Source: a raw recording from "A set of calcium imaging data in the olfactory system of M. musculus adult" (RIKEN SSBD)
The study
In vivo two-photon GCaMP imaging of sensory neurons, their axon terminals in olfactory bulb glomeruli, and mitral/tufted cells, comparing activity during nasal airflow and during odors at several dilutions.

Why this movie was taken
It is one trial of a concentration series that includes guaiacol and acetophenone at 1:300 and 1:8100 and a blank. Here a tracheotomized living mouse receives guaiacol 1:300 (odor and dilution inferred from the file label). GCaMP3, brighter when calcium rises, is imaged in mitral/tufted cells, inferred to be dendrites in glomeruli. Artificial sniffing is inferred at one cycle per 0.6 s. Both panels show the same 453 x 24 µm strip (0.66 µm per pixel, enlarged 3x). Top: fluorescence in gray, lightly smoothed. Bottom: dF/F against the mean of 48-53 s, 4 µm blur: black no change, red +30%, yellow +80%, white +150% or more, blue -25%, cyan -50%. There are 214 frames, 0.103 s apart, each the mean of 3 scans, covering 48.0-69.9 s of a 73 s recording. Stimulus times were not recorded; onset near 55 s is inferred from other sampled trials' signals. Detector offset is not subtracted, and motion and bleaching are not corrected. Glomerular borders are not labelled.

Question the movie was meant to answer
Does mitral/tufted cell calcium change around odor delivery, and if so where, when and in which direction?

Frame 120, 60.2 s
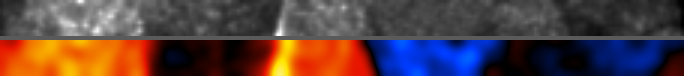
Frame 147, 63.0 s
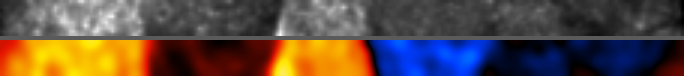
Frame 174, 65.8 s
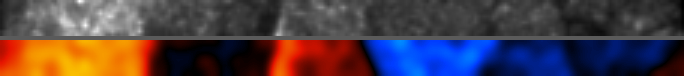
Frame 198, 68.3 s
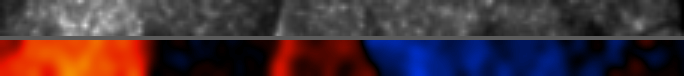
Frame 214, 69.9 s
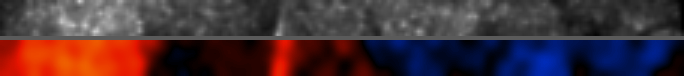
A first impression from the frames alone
Suppression releases abruptly and the rhythm returns in growing sniff-by-sniff steps. Seen: after more than 8 s nearly flat at about 25% below its mean, the tuft rises within about 0.3 s, and successive peaks climb from 12% below (68.3 s) to 4% below (68.9 s) to about 11% above (69.5 s). Suppression was flat and its end sudden, so this does not look like a slow exponential recovery. Inference: input or inhibition crosses a threshold, for example sensory neurons leaving depolarization block or desensitization as odor clears, or a persistently active inhibitory source switching off. The other odor-excited tufts show no equally sharp change then.

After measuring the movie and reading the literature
Silenced patch regains its rhythm over three sniffs
In one trial, one small patch of olfactory bulb output dendrites lost its sniff-by-sniff calcium rhythm for about 8 seconds after a strong odor, then regained it over about three sniffs, and by the last one its spatial pattern was like that before the odor.

What could not be tested comes first: there is no second guaiacol 1:300 trial, no odor trace and no sensory axon recording. The release is one event, and its cause is untested.

Before odor, the central tuft brightens with every artificial sniff. Guaiacol 1:300 drives it to +1.45 and then below baseline, where from about 60 to 68 s the rhythm is at most 16% of normal. Tufts A and C stay excited and rhythmic, so airflow has not stopped. At 68.1 s the rhythm returns, with peaks at -0.20, -0.07 and +0.17; the first is 11 SD above silence.

The reader's event is real, but 'abrupt' overstates it. A step fits about six times worse than a ramp, and none of 200 simulated steps favoured a ramp so strongly. Slowing the step by 0.3-0.5 s, an assumed indicator decay, does not rescue it; build-up over a second or more after a release near 68 s fits better and is not excluded. The level had crept up one sniff before. The reader was right that this is no slow exponential from odor end.

What returns looks like the pre-odor rhythm. The last peak's spatial pattern is within the baseline range and outside the odor range. The first peak does not discriminate. Timing relative to tufts B and F is as before; relative to E it is just outside its range.

Of 30 tuft-trials, 7 were silenced and 3 of the 7 recovered, in 3, 4 and 5 sniffs. This event is the fastest of three rather than a separate kind. Acetophenone silenced the same tuft in 2 of 2 trials with little or no prior excitation and without release by 69.9 s, so depolarization block is not required for silence here, though it may act under guaiacol.

Raw-data handling is unlikely to have produced it. Each frame averages three scans, about six frames per sniff; smoothing is spatial; the tuft shifts 0.4 px or less and flanks are stable. Black level changes the percentages (gray -42%, colour -31%) but not the sequence. The strip cuts off at 69.9 s, so full recovery is not seen.

The simplest account is waning suppression unmasking pulsed input. Nearest opened paper: PMC11908152, on dose-dependent suppression in mitral/tufted glomeruli; only the sniff-by-sniff return remains, from one trial. The source paper, probably Iwata et al. 2017, could not be read and may plot this trace.

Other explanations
(1) All-or-none switch. For: flat silence, then 11 SD in two frames. Against: pure or indicator-slowed step fits 3-6 times worse; 0 of 200 simulations. A switch followed by slow build-up, or a soft threshold in spiking or GCaMP3, is not excluded. About 12%.
(2) Sensory neurons leaving depolarization block: a possible upstream cause of the graded return, not a strict alternative. For: +1.45 excitation precedes silence, only at the higher guaiacol dose. Against: under acetophenone the same tuft is silenced 2 of 2 times with little or no prior excitation. Needs sensory axon imaging; cannot be run. Perhaps 25% as upstream cause.
(3) Waning inhibition in the bulb or inhibited sensory neurons. For: acetophenone silencing without excitation. Not separable from (2) in guaiacol. Perhaps 50% as upstream cause.
(4) Motion, focus or display. Against: shift 0.4 px or less, stable flanks, both panels agree. Under 3%.
(5) Spontaneous mitral bursting or stronger sniffs. Neighbouring rat mitral cells burst asynchronously (PMC4254087), whereas the whole tuft core rises together; E and F rise modestly at 69.5 s, so a stronger last sniff may add to that peak. About 5% as main cause.

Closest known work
Nearest opened: PMC11908152 (passages), mitral/tufted glomeruli in awake mice with odor-level-dependent suppression and non-monotonic dose curves. Same: excitation and suppression in glomerular output. Differs: the passages seen do not treat return of a sniff rhythm after odor. Left as new: only the sniff-by-sniff course of that return, in one tuft and one trial.
PMC4585128 (passages): habituation after 30 s odor, recovery by 6 min, attributed to periphery. Differs: tests later odor pulses, minutes.
PMC3432043 (passages): respiration-linked oscillation masked or revealed by excitability. Same: a hidden rhythm can reappear. Differs: current injection, rat.
PMC4254087 (passages): long silences and respiration-locked bursts in rat mitral cells. Differs: spontaneous, asynchronous.
PMC3610170 (passages): responses modelled as summed sniff transients. Differs: excitation.
PMC7378796 (passages): sniff-locked input and output. Differs: no post-odor silence.
PMC3761593 (odor afterimage): not in the open collection; title only.

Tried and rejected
Pure step and indicator-slowed step. Saturating recovery from odor end. A late-starting recovery with long time constant behaves as a ramp. Odor-like rebound: last peak matches baseline better, first peak undecided. Motion. Inverting an assumed GCaMP3 Hill curve with several backgrounds did not remove the growth. Detector floor as full account of flatness: silent level 0.169 against dark edge 0.023, display offset unknown. My earlier claim that the sharp form is distinct from recoveries elsewhere is narrowed: 3 sniffs against 4 and 5. Not runnable: repeat trials, dose dependence of release time, odor trace, sensory axons. The last literature search was refused for quota.

